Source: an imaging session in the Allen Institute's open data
# Two sets of motor cortex neurons trade places when a mouse starts to work

A neuron that fires readily in a waiting mouse may have almost nothing to do once the mouse is working. In this patch of primary motor cortex, nine excitatory cells were spontaneously active before a task began. They lost 92% of their bursts for the 16 minutes that it lasted, then returned to their old rate. Twelve other cells took over, and seven of those were almost silent at any other time.

The task was to earn water by activating one chosen neuron, and the mouse became faster within about five minutes. Yet some of the largest changes over those minutes occurred in two cells that had no control over the water and fired only after it had arrived.

All of this comes from one session in one mouse and from 24 cells picked by the experimenter, possibly for just such contrasts. The counts show which kinds of cell exist here, and cannot say how common each kind is.

## The circuit and the experiment

Excitatory neurons in layer 2/3 of motor cortex combine input from sensory cortex, frontal cortex and thalamus. They excite one another and the deeper neurons that carry commands out of the cortex. The cells studied here lay 125 µm below the surface in a five-month-old female mouse. They expressed the calcium indicator GCaMP6s and were imaged about 19 times a second. Response sizes are given as percentage changes from baseline fluorescence. A "burst" is a rise of at least 30%, which probably reflects several spikes. Isolated spikes would mostly be missed.

The mouse sat head-fixed in a tube, so it could fidget but could not run. Each trial started with a water spout withdrawing, followed 0.18 s later by a sound cue. Whenever one neuron, the conditioned cell, grew brighter than a fixed threshold, the spout stepped closer. If it travelled 6 mm within 10 s, a lick released water. A flash of light, of the kind used to mask optogenetic stimulation, followed about two seconds after each reward. The next trial waited until the cell was back below threshold.

The mouse, whose earlier training is unknown, succeeded on 109 of 110 trials. The threshold was lenient, however. Measurement noise alone moved the spout about one step a second, and 11 or 12 steps sufficed. Speed is therefore a better sign of control than success.

The same cells were watched before the task, giving four usable minutes out of five, and for most of an hour afterwards. In that hour, three blocks contained only a flash every 10 to 11 s, and two contained pulses of stimulation light. These periods have no record of trials or rewards and are called "rest" here.

Daie and colleagues (2026, preprint) found that mice learn this task within tens of trials, and that the conditioned cell increases its activity more than most of its neighbours do. This mouse fits that account. What stands out is the behaviour of the surrounding cells.

## The task silences one population and recruits another

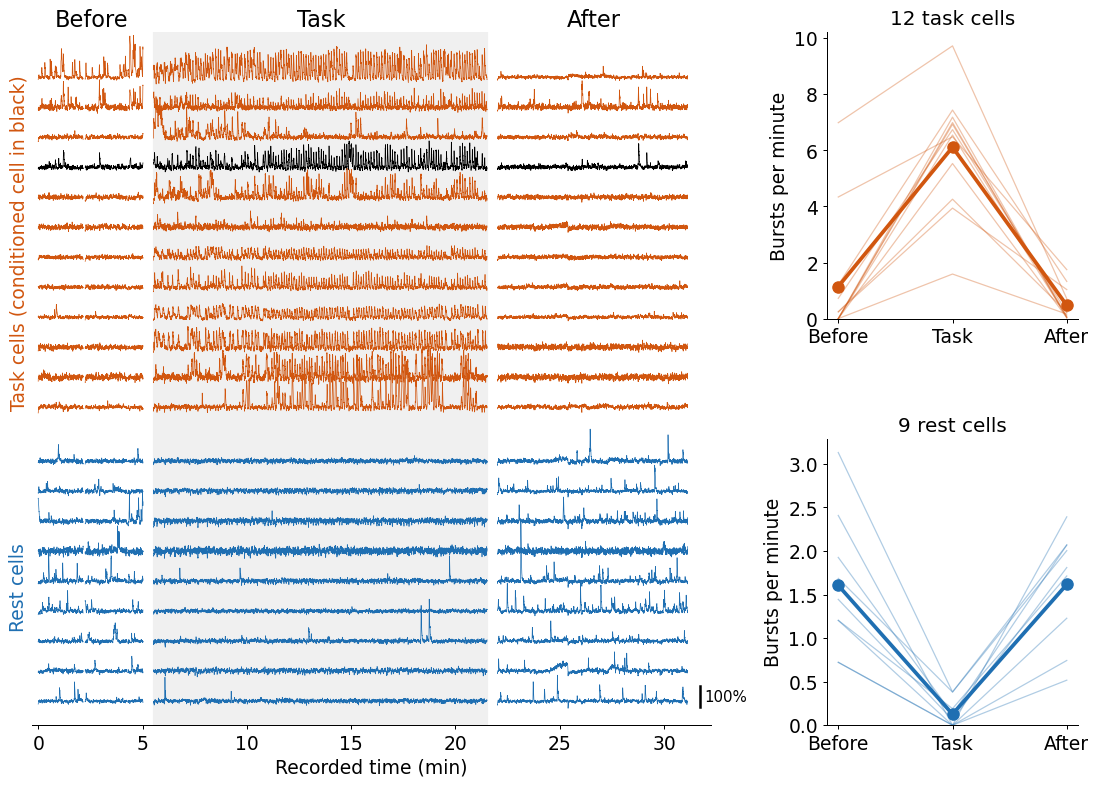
Each trace is one cell, shown before the task, during it and in the first block afterwards. Of the 24 cells, 21 changed their burst rate at least threefold between the task and the later flash blocks.

Nine were rest cells. They averaged 1.6 bursts per minute before the task, 0.13 during it and 1.6 afterwards. Together they produced 18 bursts during the task, where their resting rate predicts about 230. Four of them produced none.

Twelve were task cells, averaging 1.1 bursts per minute before, 6.1 during and 0.5 after. The seven most exclusive produced 695 bursts in the 16 minutes of the task and only 20 to 30 in 31 minutes of rest, a roughly fiftyfold difference in rate.

The switch did not wait for learning. The rest cells, which normally gave about 15 bursts a minute between them, gave three in the first minute of the task. They gave ten in the first minute recorded afterwards, which began about a minute after the task ended. Nor were they silenced only during licking. In 73 lick-free pauses of two seconds just before a trial, they burst twice, against 35 times expected.

Bleaching or a slow loss of focus would not produce a silence that reverses. The rest cells' baseline brightness during the task was on average within about 8% of its later value. Cells sorted on alternate minutes also showed an elevenfold to thirteenfold drop in the remaining minutes.

The likely cause is a change of cortical state that lasts as long as the mouse is engaged. In layer 5 of motor cortex, Schiemann and colleagues (2015) found that movement suppresses some neurons by damping the large voltage fluctuations of quiet wakefulness. At the same time, noradrenaline-dependent excitation drives other neurons harder. The rest cells here may likewise depend on resting fluctuations to reach threshold, while the task cells need specific input. Sustained inhibition would give the same result. No pupil or voltage measurements were available, so general arousal or frequent movement remains as good an explanation as anything specific to the task.

## Task cells fire in order, and the sequence can stall

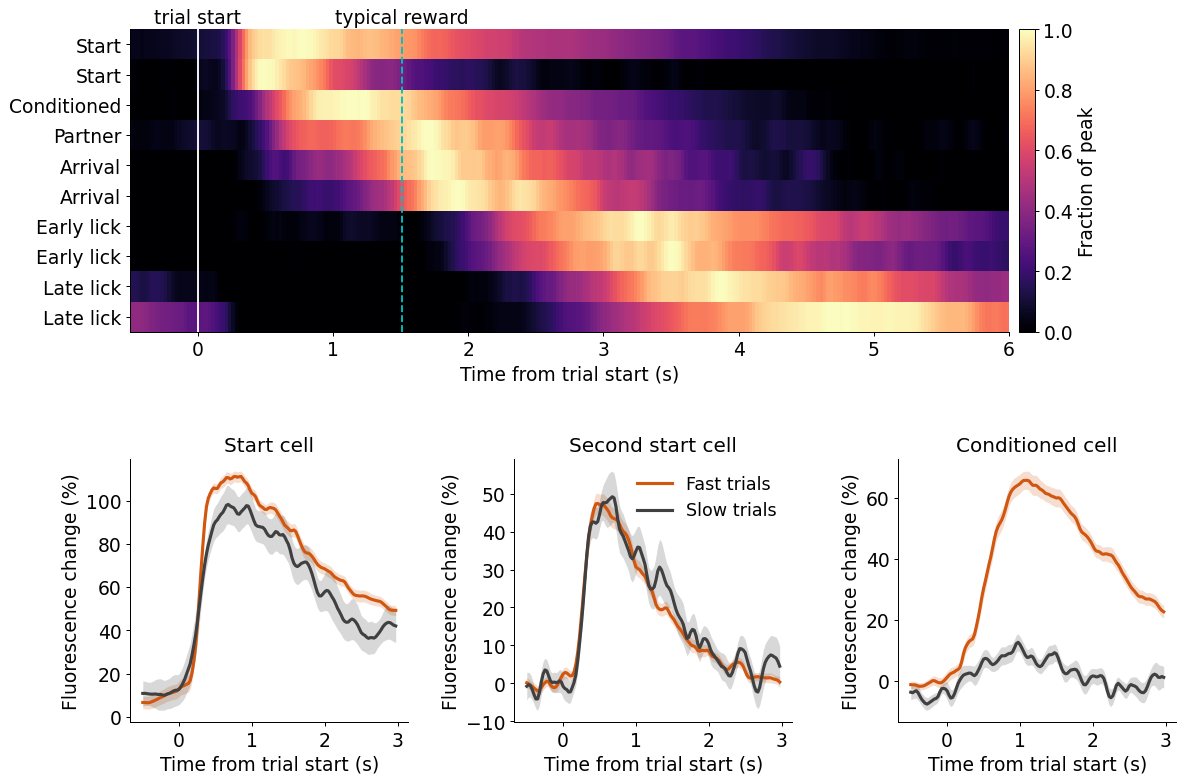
Ten of the task cells formed a sequence, shown at the top for fast trials after learning. Two start cells reached half their peak 0.28 s after the spout began to withdraw. The conditioned cell followed at 0.48 s, and a partner cell at 0.63 s. Two arrival cells rose at 1.0 and 1.4 s, as the spout came within reach. Water came at about 1.5 s. Two early lick cells then rose at 2.2 to 2.3 s, and two late lick cells at 2.9 and 3.1 s.

The timing of the cue and the reward predicted 23 to 67% of these cells' variance on held-out trials, against at most 4% when the traces were shifted in time. The indicator is slow and blurs short delays, but it cannot account for an order spread over three seconds.

The sequence did not simply run on a clock. On 19 slow trials the spout took more than three seconds to arrive or never did. The conditioned cell was necessarily weak at the start of these trials, averaging 7% in the first second against 38% on fast ones. The start cells, however, responded much as usual, as the lower panels show. One gave 77% on slow trials and 89% on fast ones, and the other gave 34% on both. The arrival and lick cells waited until the spout eventually came.

A start signal therefore reached this cortex even when the conditioned cell failed to follow. It could reflect the cue, the retreating spout or a flinch, since the brain jolted at that moment on slow and fast trials alike. Its size said little about the conditioned cell's response on the same trial (rank correlations of 0.00 and −0.18 for the two start cells). The partner cell, in contrast, rose and fell with the conditioned cell (0.60).

A plausible reading is that three drives act in turn: a dependable signal that a trial has begun, a less dependable command that recruits the conditioned cell and its partner, and input tied to the spout and to drinking. The order of firing is no evidence that these particular cells are connected.

## Learning strengthens the step after the start signal

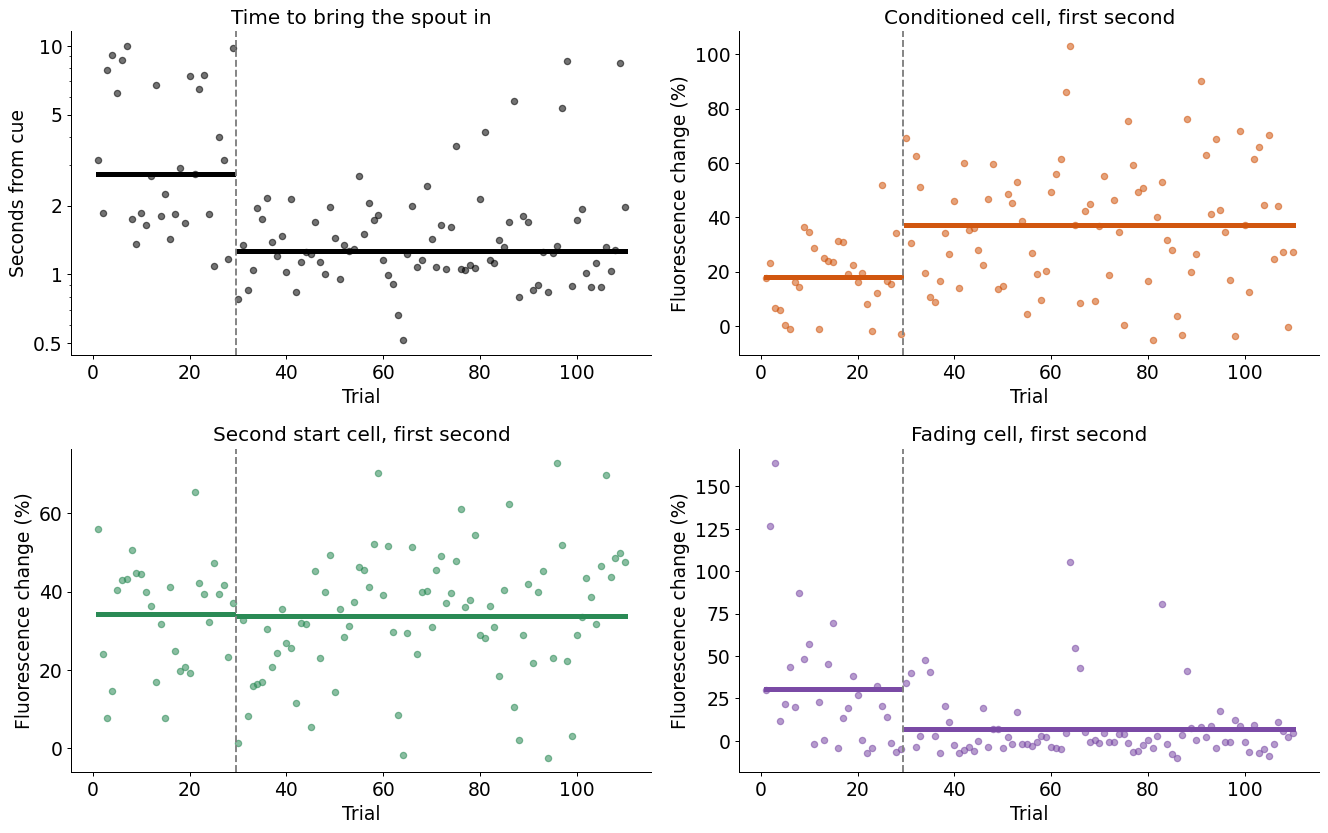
Performance changed most clearly after trial 29, a little over five minutes into the task. The median time from cue to spout arrival fell from 2.7 to 1.3 s. Slow trials fell from 13 of 29 to 6 of 81, and rewards rose from 5.2 to 7.6 per minute. Fewer than one in a thousand shuffled trial orders gave so large a step. The remaining 81 trials brought no further gain in speed.

The conditioned cell's response in the first second, which largely sets that speed, doubled from 18 to 37%. Its median onset moved from 0.92 to 0.56 s after trial start. A creeping baseline could have made a fixed threshold easier to cross, but baseline drift accounted for only about an eighth of the gain in brightness.

The start cells did not grow with it. One averaged 85% before the change and 88% after, and the other stayed at 34%. The partner cell rose from 12 to 20%, too variably to be sure of. Another task cell moved the opposite way. This fading cell was intensely active in the first three trials, but its average response fell from 30% in the first 29 trials to 7% afterwards, with occasional brief returns. It was already down to 6% in trials 21 to 29, before the mouse sped up, so its decline may be habituation rather than part of the new skill.

The gain was thus selective among cells that fire early in the trial, with no sign of a general rise in excitability. Daie and colleagues measured changes in local connectivity with learning, and proposed that these reroute preparatory activity, present before a trial begins, toward cells that drive the conditioned cell. The start cells respond mainly after the trial begins, so they do not test that idea. The growing response here could reflect local plasticity. It equally suits a mouse that has discovered which action works and now performs it promptly.

## Two drinking cells are recruited while two others hold steady

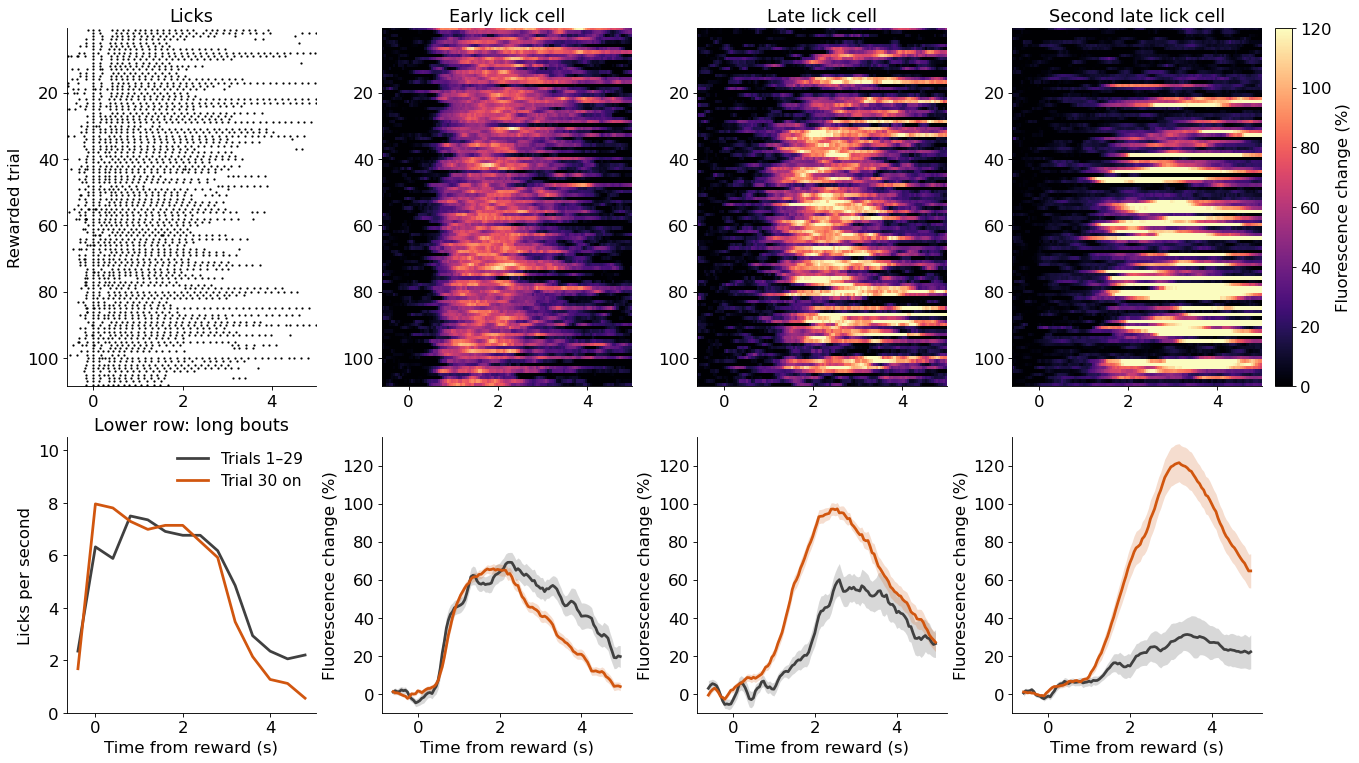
After each reward the mouse licked about seven times a second, for a median of 2.9 s. The four lick cells divided into two pairs.

The early pair reached half their peak 0.7 s after the water, and responded on 96 and 99% of rewarded trials. Their peak size was unrelated to how long the mouse drank. Seven short bouts without fresh water raised them by only 2 to 6% on average, so they may follow water or swallowing more than licking itself.

The late pair reached half their peak at 1.3 and 1.7 s, and grew larger the longer the bout lasted (rank correlations of 0.62 and 0.54 from trial 30 on). They seem to follow persistent licking and not to plan it, because their activity one to two seconds into a bout did not predict when it would end.

The late pair changed greatly during the session. The lower row of the figure compares only long bouts, those lasting more than 2.5 s after the reward. The mouse made about 17 licks in that interval in the first 29 trials, and about 18 later. Yet two seconds after the reward, one late cell's response grew from 34 to 83% and the other's from 18 to 65%. The early pair held their size, going from 39 to 36% and from 64 to 63%, although their responses ended sooner.

The first late cell also began to fire sooner, at 1.4 s after the reward compared with 2.4 s in the first 15 trials. The second responded in none of the seven long bouts of those opening trials, and in 44 of the 49 long bouts from trial 30 on. In proportion, the first gained about as much as the conditioned cell and the second more, although their firing came too late to earn anything.

The cells had not simply drifted into focus. Their baseline brightness did not rise, and the imaging plane drifted by only about a micrometre. The quicker pace of rewards may explain part of the growth. Among fast, closely spaced trials the responses still rose, from 48 to 82% and from 25 to 65%, although only eight early trials qualified.

The two pairs also fluctuated separately. With the amount of licking allowed for, the two late cells varied together from trial to trial (correlation 0.54), as did the two early cells (0.58). Correlations between the pairs ranged from −0.03 to −0.45.

The pairs probably receive different inputs. The late pair's input may build with sustained licking and reach threshold sooner as the session goes on. Plasticity could do this, but so could declining thirst, fatigue or a change in tongue and jaw movement that a lick sensor cannot see. The licking did change subtly: a brief pause just after water delivery was visible in early trials and largely disappeared later. A neural change that coincides with learning need not be part of what was learned.

## At rest, only the front of the sequence appears

The conditioned cell burst 46 times in 35 minutes of rest. Nineteen of those bursts fell within 1.5 s of a start cell's burst, where chance predicts six. Its correlation with the second start cell was already 0.47 before the task, and was 0.34 afterwards; with the first it stayed near 0.2. The association therefore preceded that day's training, and training did not strengthen it. The conditioned cell's resting rate also hardly changed, from 1.2 bursts per minute to 1.3, though the earlier figure rests on only five bursts.

The sequence went no further. The partner cell had a correlation of 0.62 with the conditioned cell during the task, and about zero both before and after it. When the conditioned cell gave a moderate burst during the task, the partner rose by 29%. With bursts of similar size at rest, the partner did not rise at all. The arrival and lick cells also stayed flat, as expected without water. The conditioned cell and its partner may share an input that is present only during the task. A burst in the conditioned cell is evidently not enough to recruit the partner.

About a third of these spontaneous bursts came with a clear sideways shift of the brain, a sign of body movement otherwise seen 8% of the time. Displacement averaged 0.9 µm around the bursts, against 0.3 µm overall. The start cells showed the same tendency, and the rest cells did not.

During the task, too, the conditioned cell's activity tracked small shifts of the brain in depth (correlation 0.6 to 0.7). About a second into a trial, the shift averaged 2.0 µm on fast trials and 0.7 µm on slow ones. It grew from 1.3 to 2.0 µm with learning, though some of it may come from the mouse starting to lick sooner.

The cell's signal is unlikely to be a mere optical effect of that motion. When the focus shifted by nearly 5 µm at rest, its brightness changed by only 8%, whereas its task response peaked near 70%. The earlier jolt at trial start changed silent cells by 16% or less and did not grow with learning. The more likely account is that the conditioned cell takes part in some body movement, which the mouse learned to use. With no video available, that movement cannot be named.

The first start cell also distinguished the two rest periods. It burst seven times a minute before the task and 0.7 times a minute afterwards, although the brain moved no more in the earlier period. Expectation of water, or disturbance while the rig was being set up, might explain this.

## A flash that followed every reward does not revive the drinking cells

The flash had followed 109 rewards, usually while the lick cells were active, so it might have become able to evoke their activity alone. It did not. Over 180 flashes at rest, no cell's average response exceeded 3%, apart from stray light that brightened all cells about equally. The lick cells were unresponsive even to the first ten flashes. This is reasonable, since a flash that comes after water predicts nothing about that water.

The start cells' occasional bursts did cluster around the regularly timed flashes, beginning about two seconds ahead of them. That hints at anticipation, but no such lead appeared in the equally regular stimulation blocks, so it remains doubtful.

The stimulation light, at nominal powers of 12 and 75 microwatts, left no detectable after-effect across 120 pulses. From 3.5 to 5.5 s after pulse onset, mean fluorescence differed from baseline by −0.1%, with an uncertainty of under one percentage point. The recording was blanked or unreliable for the first three seconds, so a brief effect cannot be excluded. The records name no light-sensitive protein.

## What this session adds

In these hand-picked cells, spontaneous activity was a poor guide to working activity. Most of the cells that were dependably active at rest dropped out during the task, and most of the trial sequence was almost absent at rest. The conditioned cell belonged to a small group that was active in both states. That may be by design, since Daie and colleagues choose already active cells for conditioning. Its link to movement suggests why the mouse could control it so quickly: the cell may already have been within reach of something the animal could do, leaving learning mainly to make it fire promptly at the start of each trial.

